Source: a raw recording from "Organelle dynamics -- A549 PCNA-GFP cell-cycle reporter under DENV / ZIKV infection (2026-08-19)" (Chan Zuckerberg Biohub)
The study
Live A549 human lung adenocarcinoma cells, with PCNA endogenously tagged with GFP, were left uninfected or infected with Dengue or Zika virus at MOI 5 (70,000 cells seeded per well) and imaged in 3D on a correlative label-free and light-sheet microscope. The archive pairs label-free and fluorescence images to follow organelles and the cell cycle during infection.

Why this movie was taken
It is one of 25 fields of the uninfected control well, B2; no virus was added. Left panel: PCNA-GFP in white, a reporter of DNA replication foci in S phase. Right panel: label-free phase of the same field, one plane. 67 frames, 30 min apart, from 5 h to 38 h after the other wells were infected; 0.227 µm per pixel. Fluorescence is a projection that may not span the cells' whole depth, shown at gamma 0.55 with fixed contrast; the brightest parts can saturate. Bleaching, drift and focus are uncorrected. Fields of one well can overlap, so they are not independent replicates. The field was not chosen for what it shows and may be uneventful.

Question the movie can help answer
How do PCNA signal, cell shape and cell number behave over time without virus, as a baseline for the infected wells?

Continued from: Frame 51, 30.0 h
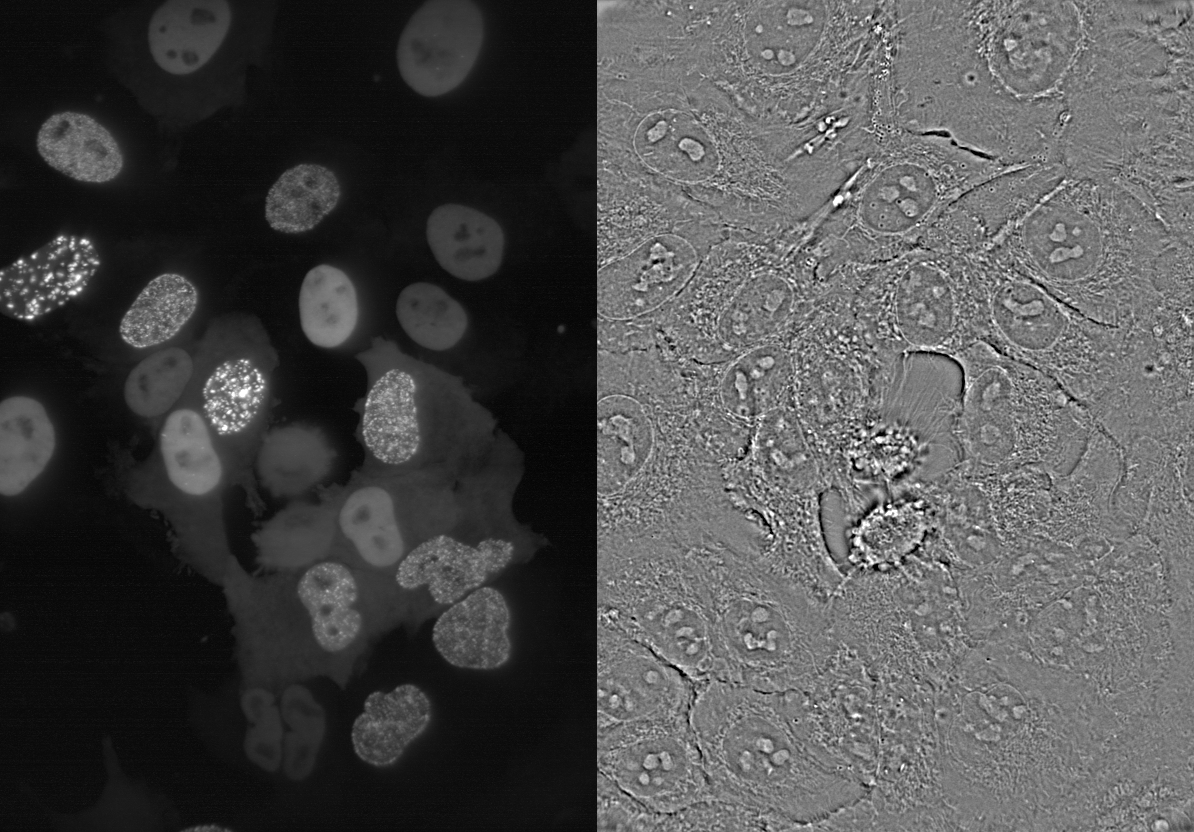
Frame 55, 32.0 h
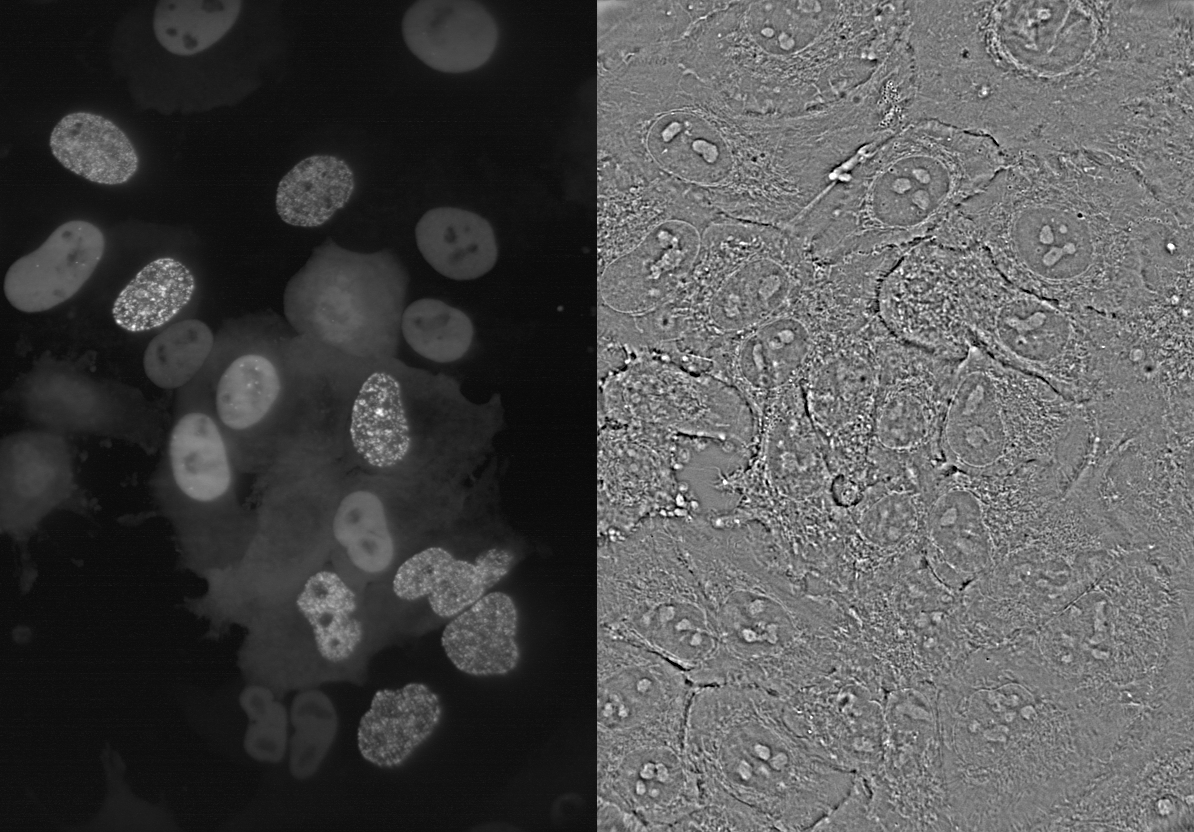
Two cells finished S phase, another divided, and a fourth entered mitosis. The large upper-side nucleus lost its sparse, bright foci between 30.0 and 30.5 h, and PCNA refilled the nucleoplasm, leaving small puncta. The central clumped nucleus kept fewer, larger foci at 31.5 h and was nearly diffuse by 32.0 h. Both probably finished clustered late-replicating chromatin as the last forks unloaded their clamps.

The border cell that left S by 27.5 h was flat at 30.5 h, round with diluted PCNA at 31.0 h, and two daughters by 31.5 h, now respreading with blebs; its G2 lasted roughly 3–4 h. The upper central cell, out of S by 29.5 h, was still interphase at 31.5 h but has now contracted and spread PCNA throughout, so its envelope has probably broken down after a G2 of 2–3 h.

The 30.0 h daughters are flat with nucleoli visible again, but their nuclei still show no PCNA excess over cytoplasm. The large upper cell remains undivided about 10.5 h after its main foci dispersed.

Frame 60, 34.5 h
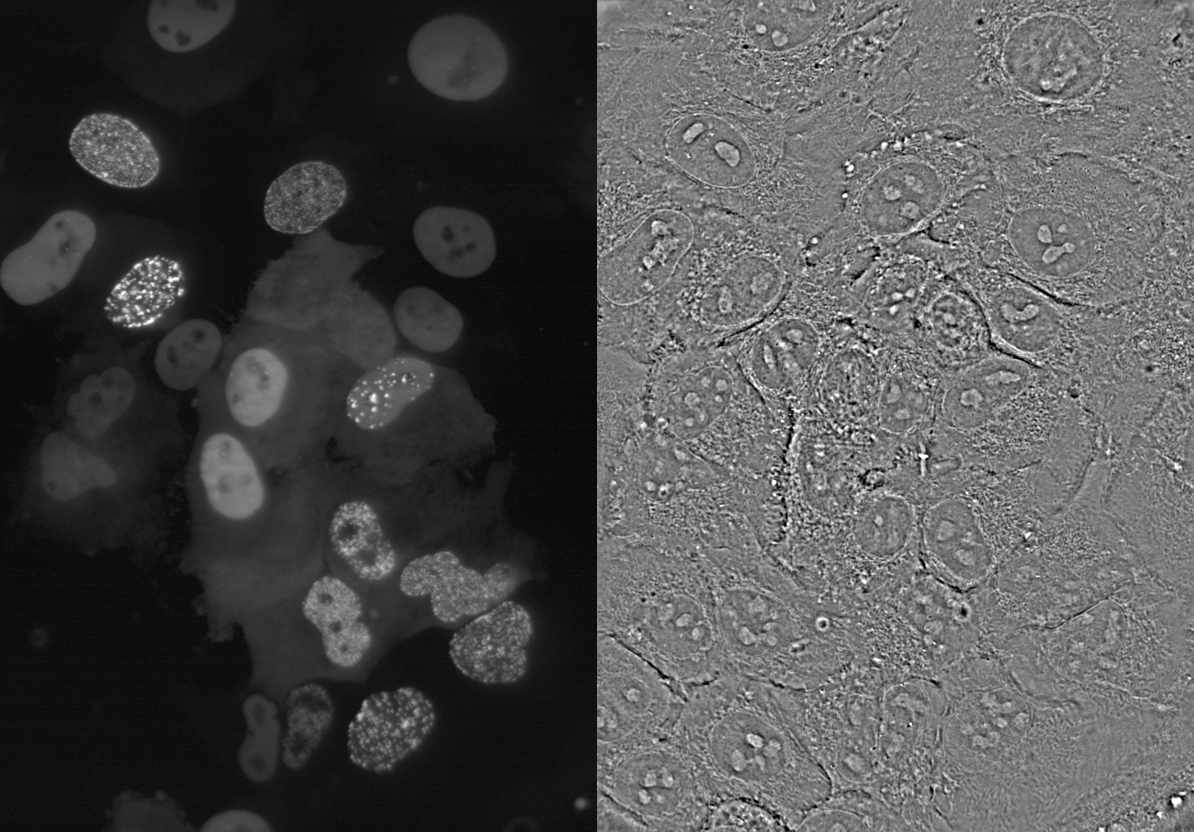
The upper central cell completed mitosis, adding a cell. At 32.5 h it was round, with a band of reduced PCNA across its middle that is probably the aligned chromosome plate, since mitotic chromatin carries no replication clamps. Two blebbing daughters were present by 33.0 h and were flat by 34.5 h, but their nuclei still hold no clear PCNA excess. The border daughters born by 31.5 h already showed nuclear PCNA by 32.5 h and dark nucleoli by 33.5 h, so recovery again varies between pairs. A cell at the lower border withdrew and rounded at 32.5 h, and an evenly PCNA-filled, blebbing cell took its place by 33.0 h, so it probably divided largely out of view.

Two cells entered S phase from G1. One of the paired dim lower nuclei gained patchy foci by 33.5 h while its neighbour stayed diffuse. The last of the four central daughters of 7.0–7.5 h went from diffuse to clumped foci between 33.5 and 34.0 h, a G1 of about 26.5 h against 10.5 h in its sister. That sister, the elongated cell, is finishing S after about 16.5 h: its crowded foci thinned to a few bright spots on refilled nucleoplasm at 34.5 h, as late forks unload. The small upper-side nucleus now has large, bright late-S foci.

The large upper cell remains undivided about 13 h after its main foci dispersed, so its G2 is very long or arrested.

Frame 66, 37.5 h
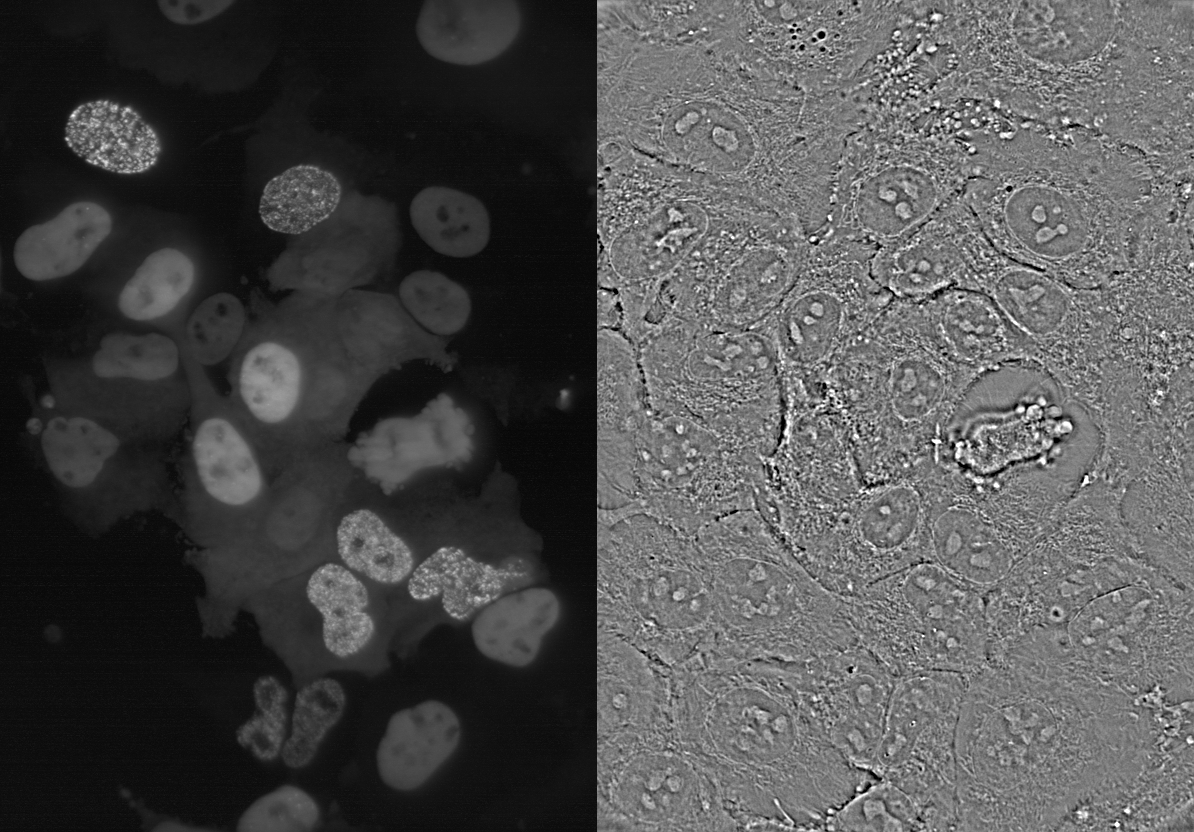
Three cells left S phase and one of them, beside the gap, has reached division, showing how closely mitosis can follow replication here. It is the elongated cell born at 7.0–7.5 h. Its nucleus lost its last bright foci between 34.5 and 35.0 h, ending about 17 h of S, and stayed flat until 36.0 h. By 36.5 h it had contracted with PCNA spread throughout, as after envelope breakdown. Round at 37.0 h, it is now elongated and blebbing heavily at both ends, probably in anaphase or cytokinesis, though separate daughters are not resolved. Its G2 lasted only about 1–2 h. By contrast, the small cell that left S by 26.5 h is still undivided after 11 h, and its neighbour that left by 32.0 h after 5.5 h.

The small upper-side nucleus and a lower nucleus turned diffuse by 35.5 h, and another near the patch edge by 36.5 h, as late forks unloaded their clamps; each had spent about 16 h in S. The dim lower nucleus that lagged its partner has had patchy foci since 36.5 h, so it entered S about 3 h later. The upper-left nucleus has coarser foci, fitting S-phase progress.

The 33.0 h daughters show only faint nuclear PCNA after 4.5 h. The large upper cell remains undivided about 16 h after S, even without virus.

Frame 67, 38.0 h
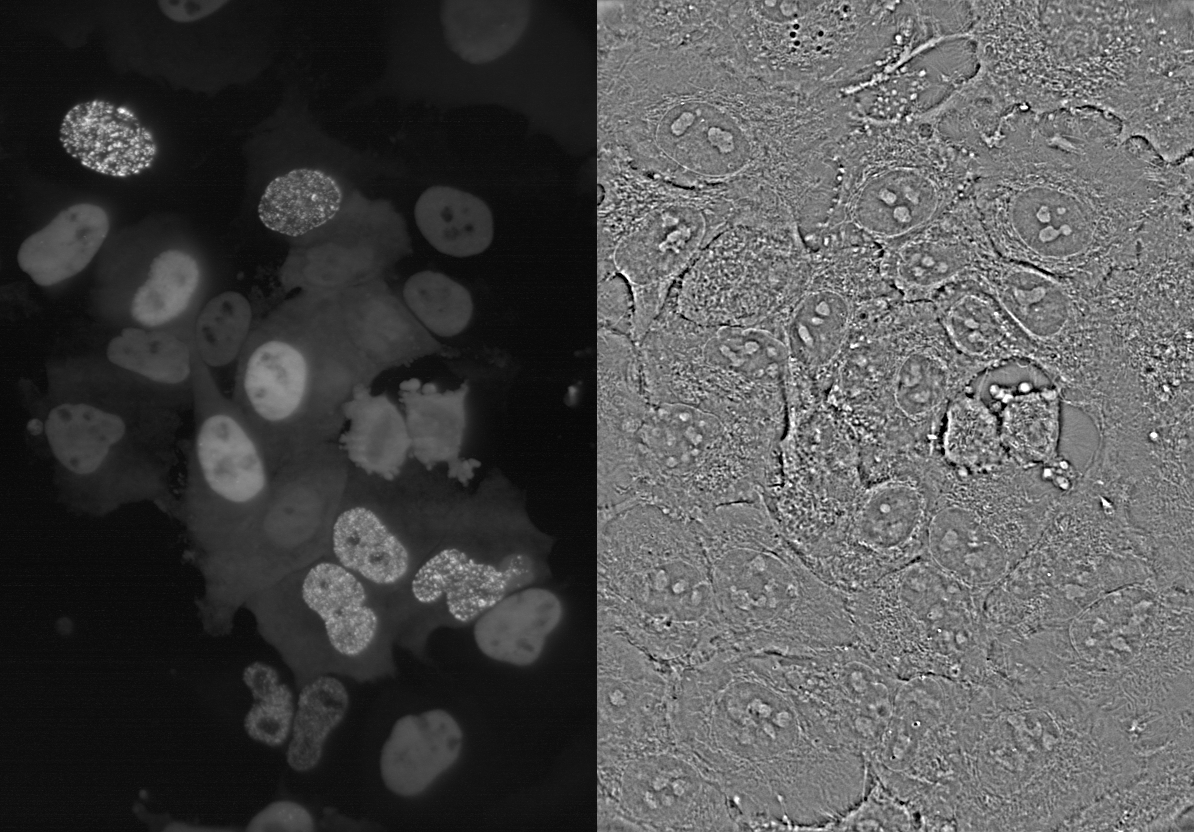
The cell beside the gap has completed division, adding one cell and closing a whole cycle within the movie. Born at 7.0–7.5 h, it spent about 10.5 h in G1, 17 h in S and 3 h in G2 and mitosis, some 30.5 h in all. The faint darker bands crossing its elongated body at 37.5 h were probably separating chromosome masses, which carry no clamps. A cleft now divides it into two compact daughters that bleb mainly away from their shared boundary, where cortical tension is presumably lower. PCNA still fills both almost evenly and phase shows no clear nucleoli, so their nuclei have not recovered.

The upper-left nucleus has brighter, coarser foci on a darker nucleoplasm, fitting further progress through S.

The large upper cell is probably entering mitosis at last, after a G2 of about 16.5 h. Its nuclear PCNA fell by over a third within 30 min while other nuclei held steady, PCNA rose through its cytoplasm to the cell edge, and its nuclear outline and nucleoli dissolved in phase. That fits a leaking envelope better than a focus change, and means delay rather than permanent arrest.

As a baseline, uninfected cells kept cycling to the end, with S phases of about 14–19.5 h and G2 usually 1–4 h but sometimes far longer.

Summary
These uninfected A549 cells cycled asynchronously, and PCNA-GFP followed them because the clamp gathers at active replication forks and returns to the soluble nuclear pool when it unloads. Four nuclei were packed with foci at 5.0 h. Clusters of nearby G1 cells began S at 13-14.5 h and 18-20.5 h, and others entered singly until about 36.5 h. In late S the foci became fewer and larger on a darkening nucleoplasm, then vanished, often within 30-60 min, while diffuse PCNA rose. After a variable G2, cells rounded on retraction fibres and PCNA spread throughout them, consistent with envelope breakdown. They usually divided within an hour or so, and their blebbing daughters soon respread. Divisions clustered at 7-11 h, with others near 14.5, 22, 30, 31.5, 33 and 38 h. Cells without detectable PCNA-GFP also divided. Meanwhile cells moved, exchanged neighbours and filled most of the early gaps.

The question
The movie answers this partly. PCNA alternated between diffuse and focal. S lasted about 14-19.5 h in eleven nuclei followed from start to finish, longer than the 7.2 h reported for HeLa [PMC3447815]. G2 was usually 1-4 h, but three cells were still undivided 6-12 h after S, and another took about 16.5 h. G1 varied most, from about 4-5 h to more than 27 h. One cell completed a whole cycle in about 30.5 h (7.5 to 38.0 h). Cells stayed flat except for brief rounding and blebbing at division (30.0, 38.0 h), and I noted no clear death. About 16 PCNA-positive nuclei were in view at 5.0 h and about 26 at 38.0 h. I followed 12 PCNA-positive divisions and a probable one at the lower border near 33 h, plus two clear and one probable division of unlabelled cells. Border crossing, drift and unlabelled cells prevent a true growth rate. One field cannot give well variability, and without infected wells it shows no viral effect.

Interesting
1. Sisters left G1 at very different times. The four daughters born at 7.0-7.5 h began S after about 10.5 and 26.5 h in one pair, and 15 and 22.5 h in the other. Four of 15 daughters born by 22.5 h never formed foci in at least 27 h, and nuclear PCNA fell by roughly a third to a half in three of them. This could be long G1 or quiescence; about 21% of A549 cells leave mitosis with low, p21-dependent CDK2 activity [PMC11876327], and PCNA loss can mark cycle exit [PMC5464964]. The timing is clear, the state is not. A CDK2 sensor with p21 would test it.

2. G2 was delayed in a minority. The large upper cell probably entered mitosis at 38.0 h, so its delay was not permanent arrest; the small gap-side cell, after a 19.5 h S phase, had not divided 11.5 h later. Leftover replication damage is one guess. γH2AX, cyclin B1 and longer tracking would separate causes.

3. Nuclear PCNA recovered within about 1-2 h in some daughters, but stayed weak for 4-5 h in others (12.5, 38.0 h). Import, PCNA abundance or G1 state could differ. Per-cell nuclear and cytoplasmic quantification with an independent import reporter would test it.

4. Several nuclei began S with bright clumps that became finer before late-S coarsening. Clustered early origins could explain this, although flattening or projection could contribute. EdU pulses with heterochromatin markers, imaged in 3D, would test it.

